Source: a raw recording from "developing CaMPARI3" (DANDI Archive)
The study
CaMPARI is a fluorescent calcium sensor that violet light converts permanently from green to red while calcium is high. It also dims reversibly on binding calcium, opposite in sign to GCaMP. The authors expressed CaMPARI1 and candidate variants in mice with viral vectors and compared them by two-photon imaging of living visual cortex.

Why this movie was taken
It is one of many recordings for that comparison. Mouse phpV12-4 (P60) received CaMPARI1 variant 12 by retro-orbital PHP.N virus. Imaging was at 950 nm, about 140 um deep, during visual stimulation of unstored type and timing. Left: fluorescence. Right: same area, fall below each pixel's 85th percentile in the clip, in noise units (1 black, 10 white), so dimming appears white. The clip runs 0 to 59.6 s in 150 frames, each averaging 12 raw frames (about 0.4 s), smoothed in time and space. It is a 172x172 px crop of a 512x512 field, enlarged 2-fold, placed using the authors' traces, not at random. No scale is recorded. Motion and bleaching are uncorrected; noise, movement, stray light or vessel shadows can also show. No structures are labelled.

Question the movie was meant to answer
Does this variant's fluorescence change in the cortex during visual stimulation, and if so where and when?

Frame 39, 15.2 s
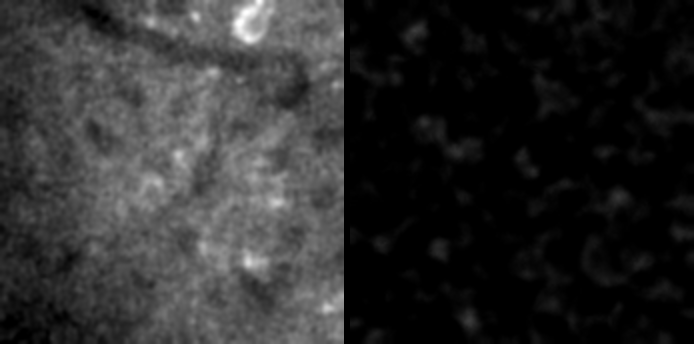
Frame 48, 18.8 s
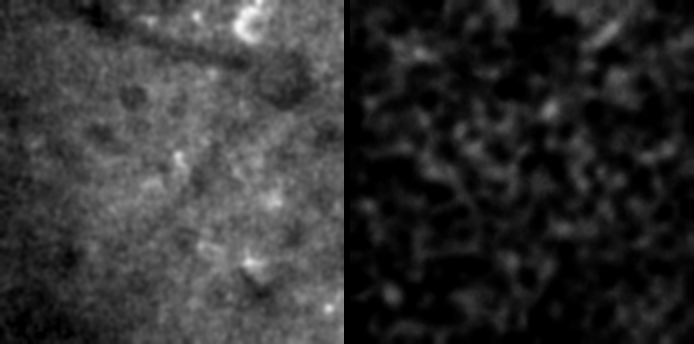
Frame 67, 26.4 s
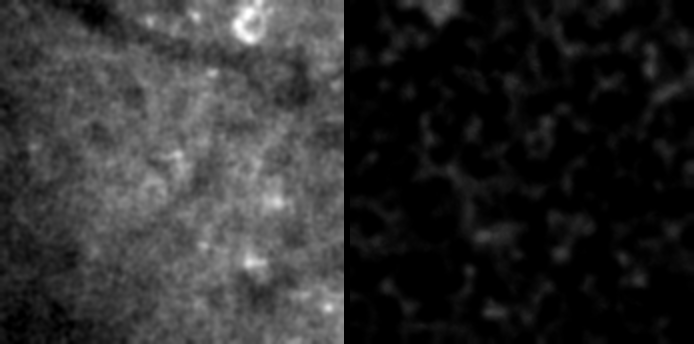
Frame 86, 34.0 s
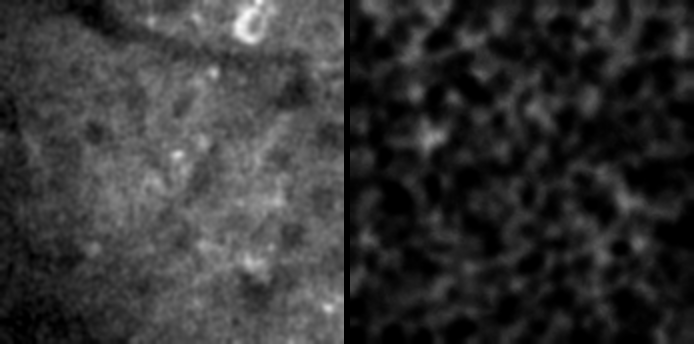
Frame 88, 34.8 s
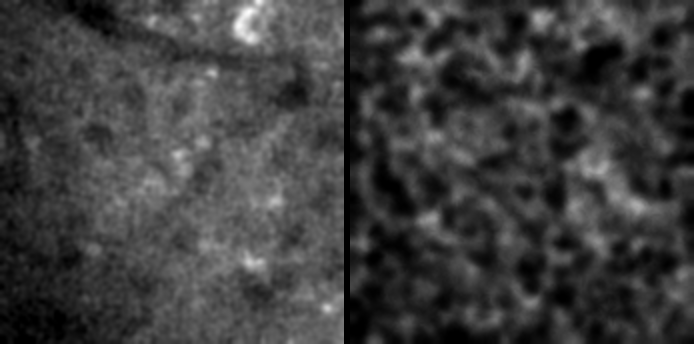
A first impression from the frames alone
The irregular neuropil dips may sit on a hidden cycle of about 4 s. Seen, using times from the notes: dimming is strongest or locally raised near 11.2, 15.2 (slight), 19.2, 23.2, 35.2, 39.2, 42.8, 47.6 and 55.6 s. These all lie within about 0.4 s of a 4 s grid, with quiet cycles near 27.2, 31.2 and 51.2 s. The soma event at 35.6 s falls at the same phase. Inference: a repeating stimulus that drives the tissue only on some trials would look like this, as would a slow vascular rhythm, or breathing aliased by the 0.4 s frame averaging. The events were picked by eye and some are weak, so chance is a real alternative. The notes call the recurrence irregular and do not test for a cycle.

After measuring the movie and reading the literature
Apparent four-second rhythm is not established
The brain tissue in this movie really does dim all at once several times, by up to about 2%, and 8 of 12 dips fit a four-second grid, but the fit does not beat chance once one allows that the period was chosen after looking, and none of five other recordings shows it alone.

Two tests the claim needs could not be run: folding the full 9640-frame recordings on a stimulus log, and a GFP control. Tests that let the period vary came out against a cycle.

What is seen is that this cropped area of visual cortex dims together several times in a minute. The main dips are 1.4 to 2.0% of the recorded mean, at 10.8, 19.2, 23.2 and 35.2 s, with smaller ones later. All four quadrants share them. The first reader saw these correctly.

After 9 s, 8 of 12 minima fall within 0.4 s of a 4 s grid, in both panels. The reader's list leaves out minima at 30.0, 52.0 and 58.4 s, and near 31.2 s, a grid time, brightness peaks. Of three earlier minima, hidden from the right panel by bleaching, one fits.

With the period fixed at 4.0 s the clip looks rhythmic: minima p=0.003-0.005, autocorrelation p=0.04, and both halves share a phase, p=0.02-0.03. But that period was picked by eye from this trace. When it is free, p is 0.15-0.21 for minima and 0.29-0.50 for the halves, and the spectrum shows no excess near 0.25 Hz (p=0.25). The tests would catch a steady 0.6% rhythm nine times in ten, but the fitted one is only 0.2%. A weak cycle is not excluded.

None of five other recordings, one from the same mouse, shows it alone. Aligned by raw frame number, the six together are borderline (p about 0.05-0.06), five without this one are not (0.18-0.19), and pooled minima show nothing.

The question stays open because closely related CaMPARI work showed 4 s gratings with 4 or 8 s of gray (PMC9871923), and forty 8 s trials would nearly fill this recording's 9640 frames (inference). A 4 s half-cycle would then be an ordinary sensory response. An 8 s fold is not significant either (p 0.07-0.35).

The cause of the dips is untested. Coherent neuropil calcium and blood-related shading are both known in this tissue; the visible vessel does not support dilation, while focus and y-shift covary with brightness. Averaging could pass about a tenth of a breathing rhythm as 0.25 Hz, enough for the 0.2% component but not for the dips. The soma dip is real but coincides with the largest global dip.

Conclusion: real irregular dips in one clip; a 4 s cycle is not established.

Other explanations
1. Stimulus-paced response (4 s grating, 4 s gray), about 22%. For: similar CaMPARI work used 8 directions, 4 s gratings, 4 or 8 s gray, 5 repeats, 950 nm, 30 frames/s; 40 x 8 s = 9600 frames against 9640 stored (arithmetic, inference); pooled 4 s lock p 0.051-0.065; pooled 8 s with three harmonics p 0.074-0.11. Against: no timing stored; pooled 8 s fundamental alone p=0.35, and without this clip 0.17-0.34; minima fall on both halves of an 8 s cycle; pooled minima p 0.45-0.49. A common-phase 0.2% component at 4 s in all six clips would be found 95% of the time, but different protocols or start delays would weaken this.
2. Slow vasomotion or haemodynamic shading as a true 4 s cycle, about 8%. GFP shows changes of about 1% in two-photon V1 imaging. The visible vessel's shadow relates weakly to brightness (r at most 0.25, in the direction opposite to dilation causing dimming); overlying vessels and capillaries are untested.
3. Breathing aliased by the 0.4 s averaging, about 5%. A 12-frame mean passes 11% of a 2.25 Hz and 9% of a 2.75 Hz signal, both of which alias to 0.25 Hz. A steady 2% breathing modulation could therefore give the fitted 0.2%, but not the 1.4-2.0% dips; shift sd is 0.05 px. Untested on raw frames.
4. Focus or z-drift, about 5%: contrast correlates with brightness at 0.38-0.42 and y-shift at 0.47-0.52. A motion share in the dips is not excluded.
5. Additive stray light: vessel lumen changes 0.72 times as much as the mean, weakly against.
6. The soma event: a real local dip, trough 35.6-36.0 s, raw drop 9-10% including the global dip. It coincides with the largest global dip, so it is not an independent beat. A second local dip site had events at 29.2 and 39.2 s, one off and one on the grid.

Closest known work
Nearest: PMC9871923 (opened): CaMPARI1 vs CaMPARI2, two-photon V1, 950 nm, 30 frames/s, 4 s gratings with 4 or 8 s gray. Same kind of experiment; differs in local AAV and analysis cell by cell; passages read report no neuropil cycle.
PMC6202339 (opened): CaMPARI2 in V1, 4 s grating and 8 s blank, neuropil corrected at 0.6; no neuropil rhythm in passages read.
PMC5519560 (opened): V1 neuropil is driven by gratings and coherent over at least 200 um, more so under light anaesthesia. Same kind of global signal; other indicators and stimulus timing.
PMC12119086 (opened): blood-related GFP changes of about 1% in two-photon V1. Similar size, another cause, not a rhythm.
PMC11023696 (opened): 0.25 Hz visual stimulation entrains 0.25 Hz vasomotion after training. Same frequency, but a known stimulus, awake mice, wide-field or fibre recording, none in novices.
Left as new: nothing established; only an untested 4 s alignment in one clip.

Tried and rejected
- Phase-shuffled surrogates (the reader's proposal) keep the power spectrum, so cannot test a spectral peak; AR(1) noise used.
- Lateral motion as main cause: shift sd 0.05 px, though y-shift does covary with brightness.
- Dilation of the visible vessel: no relation of the right sign.
- Common spatial pattern of the dips: map correlations at most 0.16, limited by pixel noise.
- First soma search found a bright top cell (discarded); redone. The right-panel list that failed in a check was rerun in a check.
- Corrected from my first draft: I had said the three early minima do not follow the grid (1 of 3 does), dismissed the split-half phases of a check as noise (tested in a check: p 0.02-0.03 fixed, 0.29-0.50 free), left out the autocorrelation p=0.041, and overstated how fully averaging removes breathing.
- Excerpt and processing: the clip was chosen around a local dip in the authors' traces, which can favour a large event near its middle. Averaging and 0.4 s smoothing do not create a 4 s grid, but can alias breathing; the right panel's baseline hides events before 9 s. The 172 px crop cannot show whether dips cover the whole 512 px field.

